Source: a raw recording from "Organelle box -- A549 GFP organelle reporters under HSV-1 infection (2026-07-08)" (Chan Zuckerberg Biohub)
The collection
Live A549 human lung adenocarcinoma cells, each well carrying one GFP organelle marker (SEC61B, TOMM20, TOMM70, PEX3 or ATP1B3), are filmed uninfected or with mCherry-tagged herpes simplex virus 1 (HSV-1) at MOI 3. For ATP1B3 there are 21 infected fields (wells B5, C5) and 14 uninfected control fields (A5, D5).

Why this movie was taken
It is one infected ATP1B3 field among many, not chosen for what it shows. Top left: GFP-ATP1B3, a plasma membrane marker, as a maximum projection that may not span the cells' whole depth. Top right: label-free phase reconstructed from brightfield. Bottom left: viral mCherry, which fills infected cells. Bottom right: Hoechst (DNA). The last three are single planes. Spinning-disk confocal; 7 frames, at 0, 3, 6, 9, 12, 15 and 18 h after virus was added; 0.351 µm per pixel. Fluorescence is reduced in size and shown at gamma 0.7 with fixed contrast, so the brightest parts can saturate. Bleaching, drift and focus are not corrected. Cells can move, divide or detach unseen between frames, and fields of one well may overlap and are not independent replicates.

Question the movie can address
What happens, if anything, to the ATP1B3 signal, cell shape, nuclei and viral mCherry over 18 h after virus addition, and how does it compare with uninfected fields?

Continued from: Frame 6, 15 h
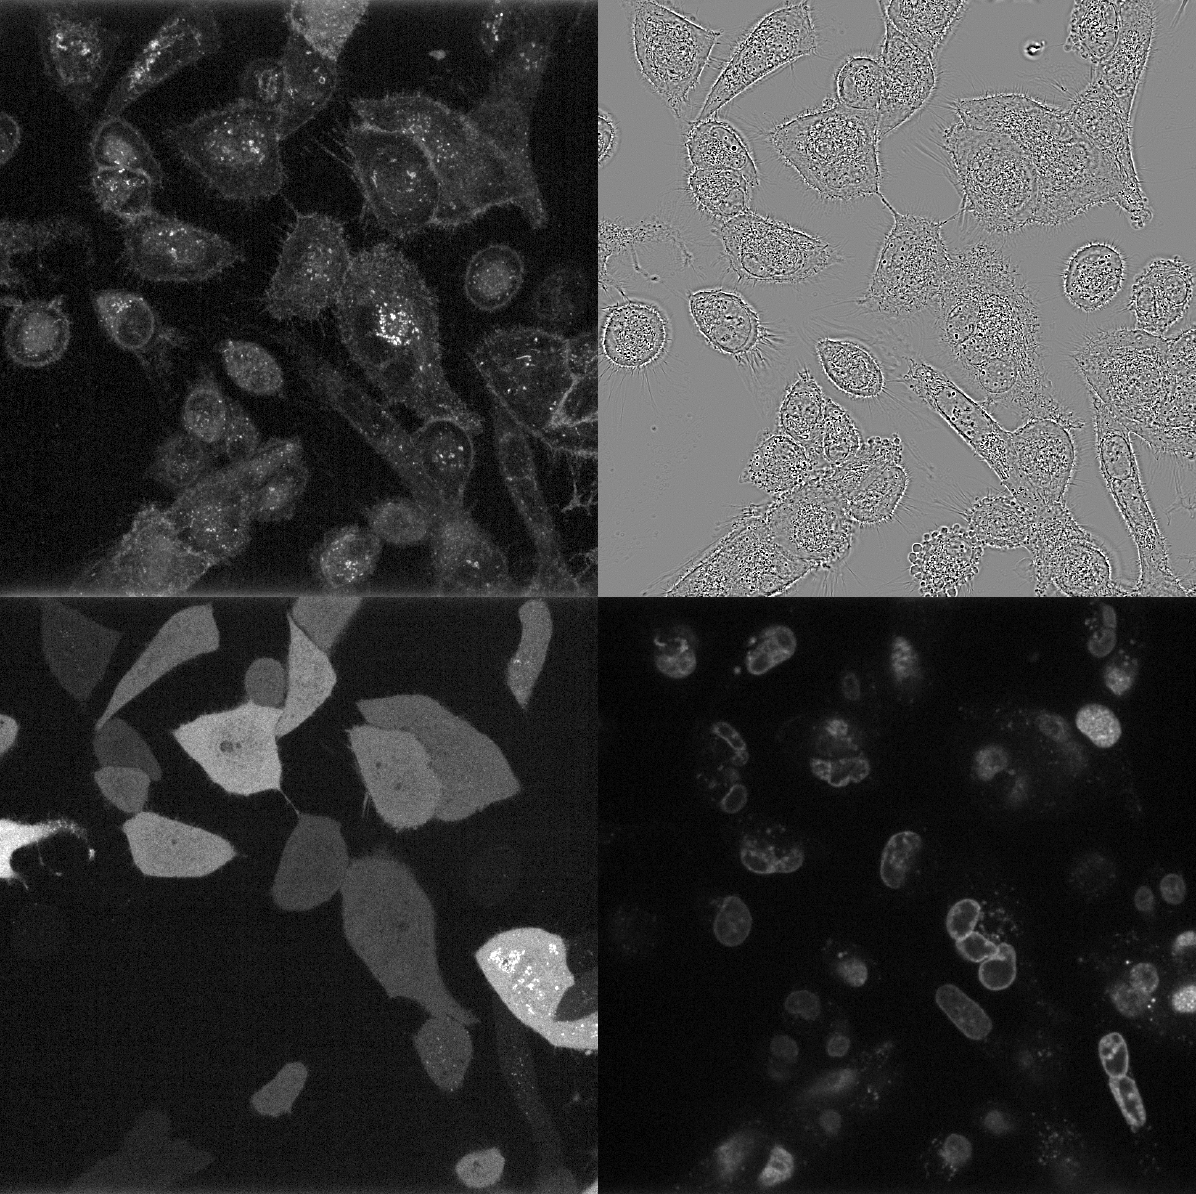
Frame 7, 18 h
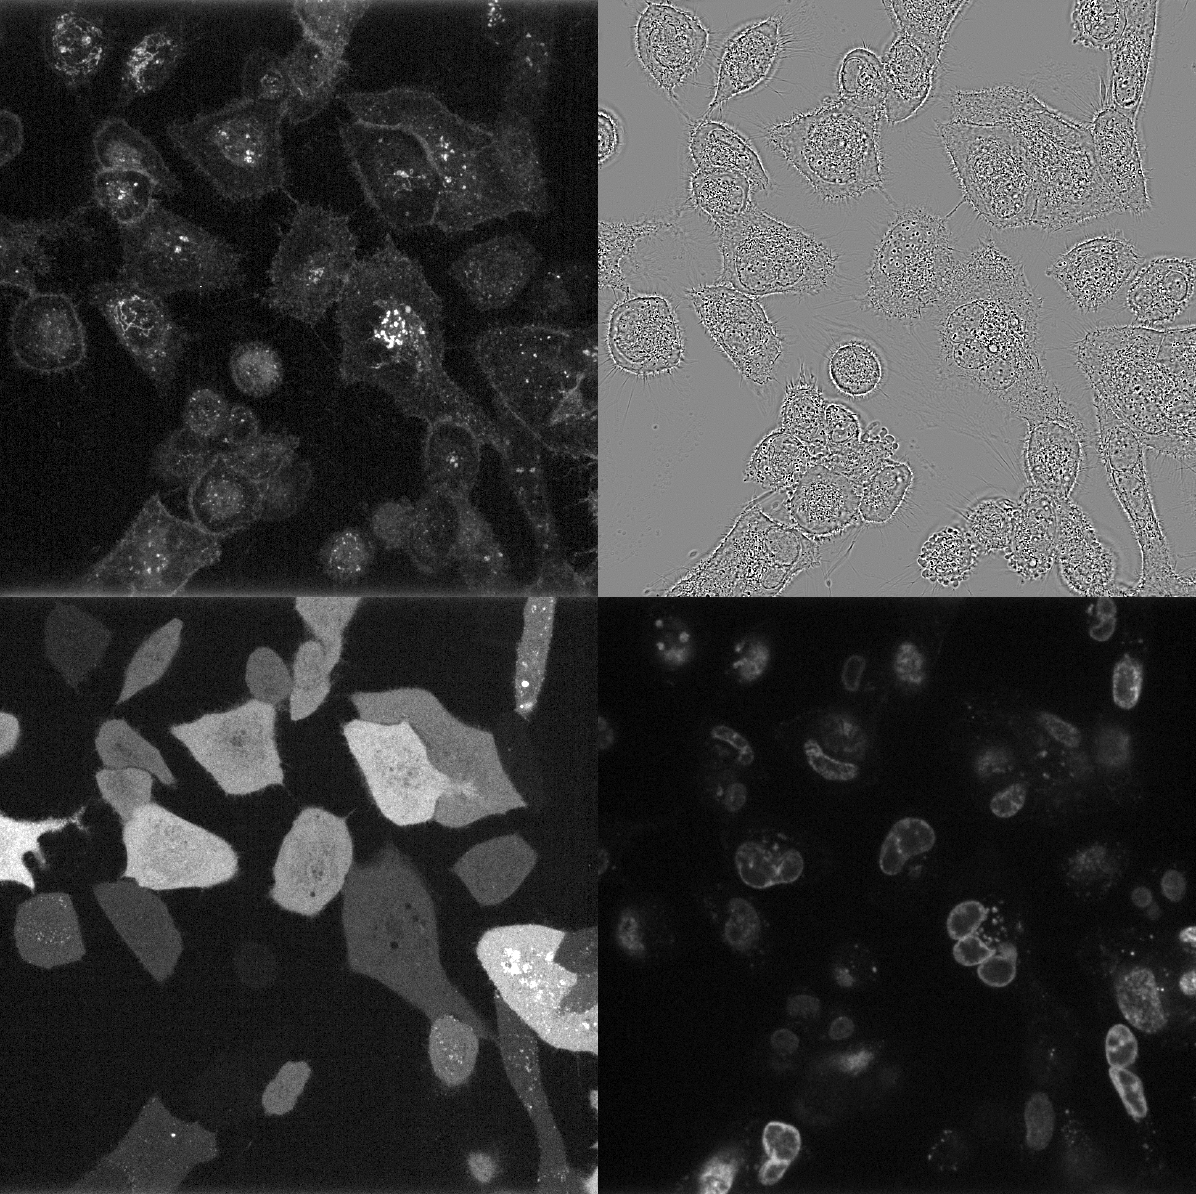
Infection is still recruiting cells on staggered schedules. Viral mCherry has now risen in three cells that were nearly negative at 15 h: two below the left-hand chain and one right of the multinucleate cell. It has climbed about fourfold in the binucleate cell's lower neighbour, while the binucleate and multinucleate cells stay near plateau. The upper-right pair keep unequal mCherry across a sharp ATP1B3 border even as one extends a lobe over the other, again arguing against fusion.

The three newly positive cells were rounded or retracted and have since re-spread, so rounding in this sheet is reversible and not by itself a sign of death. The lower cluster remains rounded and blebbing. The left-edge remnant still holds bright mCherry, so its contents have not simply leaked away.

ATP1B3 forms larger puncta beside the multinucleate cell's nuclei, near vacuoles that exclude mCherry, and bright perinuclear networks in one newly positive cell and the two upper-left infected cells. In HSV-1-infected fibroblasts, early endosomes gather at the Golgi region before the Golgi fragments (PMC7948757), so similar remodelling is plausible here, but faint surface signal persists. Infected nuclei retain Hoechst rims in many cells.

Uninfected fields end as nearly closed, dividing sheets with textured nuclei and most of their ATP1B3 signal. The retraction, the marker loss beyond bleaching and the emptied nuclei are therefore associated with infection, although the signal of each cell's mCherry does not predict how much marker it lost.

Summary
HSV-1 uses the host nucleus to express and copy its genome, and this field shows each A549 cell doing so on its own schedule. ATP1B3, which helps the sodium pump reach the surface, starts at contacts, edges and a perinuclear pool. At 0–3 h no cell shows viral mCherry and the sheet behaves like uninfected ones. By 6 h mCherry is faint in two cells, while the sheet is already opening. At 9–12 h expression rises and spreads, and by 12 h several positive nuclei have Hoechst rims or strands around pale interiors, probably because replication compartments displace chromatin. By 15–18 h further cells turn positive, some early ones level off, and the left-edge cell has collapsed into a bright remnant. Diffuse ATP1B3 falls far more than in uninfected fields, while coarse puncta and perinuclear networks stand out, consistent with Golgi or endosomal remodelling. Some rounded cells re-spread and turn positive, but a lower cluster stays rounded and blebbing, mostly without detectable mCherry.

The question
Largely yes, as an association. mCherry is absent at 0–3 h, faint at 6 h (about 4% of cell area), and reaches about 38% at 12 h and 62% at 18 h. Cell cover falls from about 94% at 6 h to 79% at 18 h, whereas four uninfected fields from two wells rise to 98–100% and keep dividing; an infected field in well B5 retracts like this one. ATP1B3 signal around nuclei falls to about 30% of its start (34% in B5), against 67–91% in uninfected fields, so bleaching explains only part. Retraction, thickness and focus may contribute to the rest, and internalisation, degradation or reduced synthesis cannot be separated. Neither retraction nor dimming tracks a cell's mCherry. ATP1B3 persists at borders. Strongly emptied nuclei appear in positive cells by 12 h; one cell's multiple nuclei had rims at 0 h. Only two infected and four control fields were compared, so well-to-well differences remain possible.

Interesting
1. Retraction and ATP1B3 loss occur as strongly in cells with little or no mCherry, and several lower cells round and bleb by 15–18 h. Uninfected fields imaged alike do neither, which weighs against imaging stress. Expression below detection, stalled infection or signals from the inoculum or infected neighbours could explain it. The mismatch is clear, the cause unknown. Immediate-early protein staining (ICP4), a caspase reporter and UV-inactivated virus would help separate these.

2. The multinucleate cell develops the largest ATP1B3 puncta beside its nuclei, although its mCherry plateaus low. Its biggest puncta roughly double in area, but their peak brightness halves while the surroundings fall to a third, so much of the contrast comes from diffuse loss. Pump subunits may be held in Golgi or endosomes, but this cell was punctate at 0 h. Moderate confidence in the coarsening, low in the mechanism. Golgi, endosome and lysosome markers plus surface labelling of ATP1B3 could test it.

3. Bright mCherry puncta appear in right-edge cells from 9–12 h, and in the right-hand spindle and upper-right elongated cell by 15–18 h. They do not coincide with ATP1B3 puncta. They may be lysosomal mCherry, which resists degradation, or protein aggregates. The puncta are clear, their identity a guess. LAMP1 co-labelling, lysosomal inhibition and correlative electron microscopy would test this.

